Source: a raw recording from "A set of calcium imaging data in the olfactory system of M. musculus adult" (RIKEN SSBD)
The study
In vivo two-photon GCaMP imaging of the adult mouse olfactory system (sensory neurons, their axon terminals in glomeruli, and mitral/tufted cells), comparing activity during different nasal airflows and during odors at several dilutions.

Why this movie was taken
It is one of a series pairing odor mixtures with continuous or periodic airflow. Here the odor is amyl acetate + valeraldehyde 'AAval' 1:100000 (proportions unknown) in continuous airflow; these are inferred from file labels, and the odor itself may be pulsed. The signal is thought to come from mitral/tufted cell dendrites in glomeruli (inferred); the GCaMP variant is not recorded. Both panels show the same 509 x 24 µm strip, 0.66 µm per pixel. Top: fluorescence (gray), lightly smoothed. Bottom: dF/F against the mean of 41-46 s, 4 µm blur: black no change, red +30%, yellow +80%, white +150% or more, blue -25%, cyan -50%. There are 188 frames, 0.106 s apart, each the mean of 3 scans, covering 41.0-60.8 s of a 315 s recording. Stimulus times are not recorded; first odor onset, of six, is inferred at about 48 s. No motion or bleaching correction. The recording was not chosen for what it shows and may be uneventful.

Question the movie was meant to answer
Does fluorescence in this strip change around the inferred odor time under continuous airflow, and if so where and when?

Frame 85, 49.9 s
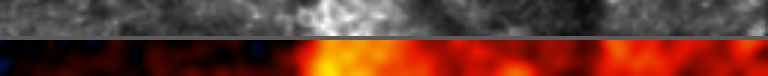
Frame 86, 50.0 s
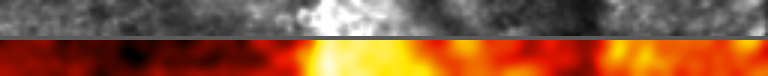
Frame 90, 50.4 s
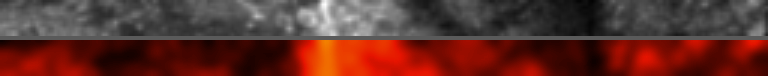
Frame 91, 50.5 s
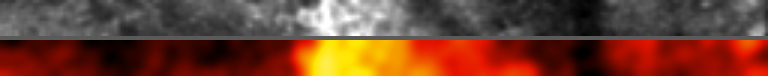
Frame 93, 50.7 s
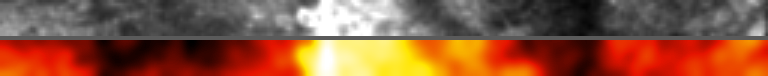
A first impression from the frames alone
One pair of calcium surges 0.6 s apart, despite continuous airflow. Frames: the centre peaks near 120% at about 50.1 s, falls to about 35% at 50.4 s, then returns to about 110% at 50.6-50.7 s. No third surge follows in the next 9 s. Steady flow should remove sniff-paced drive, yet the spacing equals the 0.6 s artificial sniff of the periodic-airflow companion recordings. Inference: the odor or air may still arrive in pulses, the animal's breathing may gate it, or the bulb may burst intrinsically, for example through external tufted cells. A carry-over of recently entrained sniff timing is a more speculative option.

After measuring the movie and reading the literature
Two-burst smell response likely copies two odor pulses
In one recording made during supposedly steady airflow, a strip of mouse olfactory bulb lit up twice about 0.6 seconds apart, much as it did in two recordings with artificial sniffs at that rate, so the odor itself probably arrived in two pulses, though no stimulus log exists to prove it.

What cannot be tested comes first. There is no valve, odor, flow or breathing trace, and only one of six presentations in the one continuous-airflow movie available. The cause below is inferred.

The pair of surges is seen. In the central glomerular neuropil fluorescence rises at 49.9 s, peaks at 50.11 s, falls to about a third, peaks again at 50.71 s and is back to baseline by 51.2 s, with no third surge. Peaks of 50-200% stand on fluctuations of 4-7%. Clipping, movement, repeated frames and three-scan averaging do not account for it. The interval is 0.60 s in the centre but averages 0.625 s, range 0.54-0.78 s, over 17 of 24 strong strips.

If odor and air were both constant, one sustained or adapting response would be expected. The two periodic-airflow movies of the same strip show two large peaks at the artificial sniff interval, over a 0.6-s ripple lasting the whole movie. Shifted in time, their responses nearly superimpose on this one in 3 of 6 regions (r 0.94-0.98). The strength of the second peak also follows the same profile along the strip in the 17 strong strips (r 0.92 and 0.89), as well as the two periodic movies agree with each other (0.93). Over all 24 strips the match drops to 0.52 and 0.70, because the weak left-middle part behaves differently.

The ripple is missing here: 0.8% against 13-14%. So the 0.6-s timing is visible only while odor is present. Removing the calcium decay leaves two separate drives. Whether drive stops fully in between depends on the assumed decay: near zero with 0.2 s, still 16-35% of maximum with 0.1 s.

The simplest account is odor delivered in sniff-like pulses within steady air, which the record says is possible. I put this at about 75%. A flow disturbance tied to the odor valve is the main rival. Breathing would be expected to leave a ripple in these air-sensitive glomeruli; only a weak 1.7% component at 1.04 Hz is found. Intrinsic bursting is not excluded, but must match the machine's interval and the regional profile and then stop after two cycles. Remembered sniff timing has only the interval in its favour.

Nothing new is established. Mouse mitral/tufted cells already follow odor pulses (PMC9145232), and continuous clean flow gave no slow rhythm in rats (PMC3027679). The probable source, Iwata et al. 2017, could not be read. The first reader saw the event correctly and listed the likely cause; the entrainment reading is unsupported and the intrinsic one untested.

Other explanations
(a) Flow disturbed or pulsed only while the odor valve is open, about 10%. For: gives the same pair. Against: no ripple outside the odor; but a valve-bound flow change cannot be tested here.
(b) Breathing gates the odor, about 7%. For: a weak 1.66% component at 1.04 Hz and 0.81% at 1.67 Hz remain in the continuous movie, and small flow changes could matter more with odor. Against: no component above 1.7% from 0.5 to 4.6 Hz in the region average, while the same regions show 13-14% air ripple in the 2 periodic movies; the interval is the machine's. Tracheotomy is not recorded.
(c) Intrinsic bursting or adaptation and rebound during one constant odor pulse of about 1 s, about 5%. For: cannot be excluded without an odor trace; drive between surges is not certainly zero; the interval varies by place. Against: near-equal second peak in C and M, near-synchronous in regions of different strength, no third cycle. External tufted bursting itself is established knowledge, not tested.
(d) Carry-over of entrained sniff timing, about 1%. For: the interval only. Against: no such rhythm in the 9 s before or after.
(e) Display, motion, lamp, averaging artefact, about 2%. Tested: clipping, motion and repeated frames do not make it. Averaging 3 scans (0.106 s) smooths peaks and limits timing but still gives nearly 6 samples per 0.6 s, and would not make a deep trough. The excerpt hides the other five presentations, so it prevents a repeat test.

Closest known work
Nearest: PMC9145232 (opened): mouse mitral/tufted cells follow odor pulse trains at 2 to 20 Hz, better than constant odor. Same: output copies odor pulses. Differs: natural breathing, electrical recording. Left as new: nothing established; only a two-pulse example in one imaging strip under steady air, if the odor was pulsed.
PMC3027679 (opened): anesthetized rats, nasal flow uncoupled from breathing; continuous deodorized flow never produced a slow rhythm (27 trials, 3 rats). Same: no rhythm under steady air. Differs: rat, field potentials, no odor in that test.
PMC6597857 (opened in passages): artificial inhalation with GCaMP, inhalation-linked transients. Differs: 0.25 Hz; no continuous-flow comparison in the passages read.
PMC7378796 (opened in passages): sniff-locking of GCaMP signals; no odor-pulse test in passages read.
PMC8127944 (abstract only): mitral/tufted populations and odor plumes.

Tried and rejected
Clipping as the cause of equal peaks: rejected (2,099 unclipped pixels). Motion and repeated frames: rejected. Hidden sniff-rate rhythm outside the pair: not found, with the 2 periodic movies as positive control. A match in every region: rejected, it holds in strong strips only. Complete cessation of drive between the surges: not established, depends on assumed decay. A uniform 0.60 s interval: rejected. Presumed second continuous movie: unavailable. Source paper: not available. PMC7873010 was opened for an account of the airflow experiment and gave none. The left-middle region fluctuates +/-7% at baseline and its timing is unreliable.

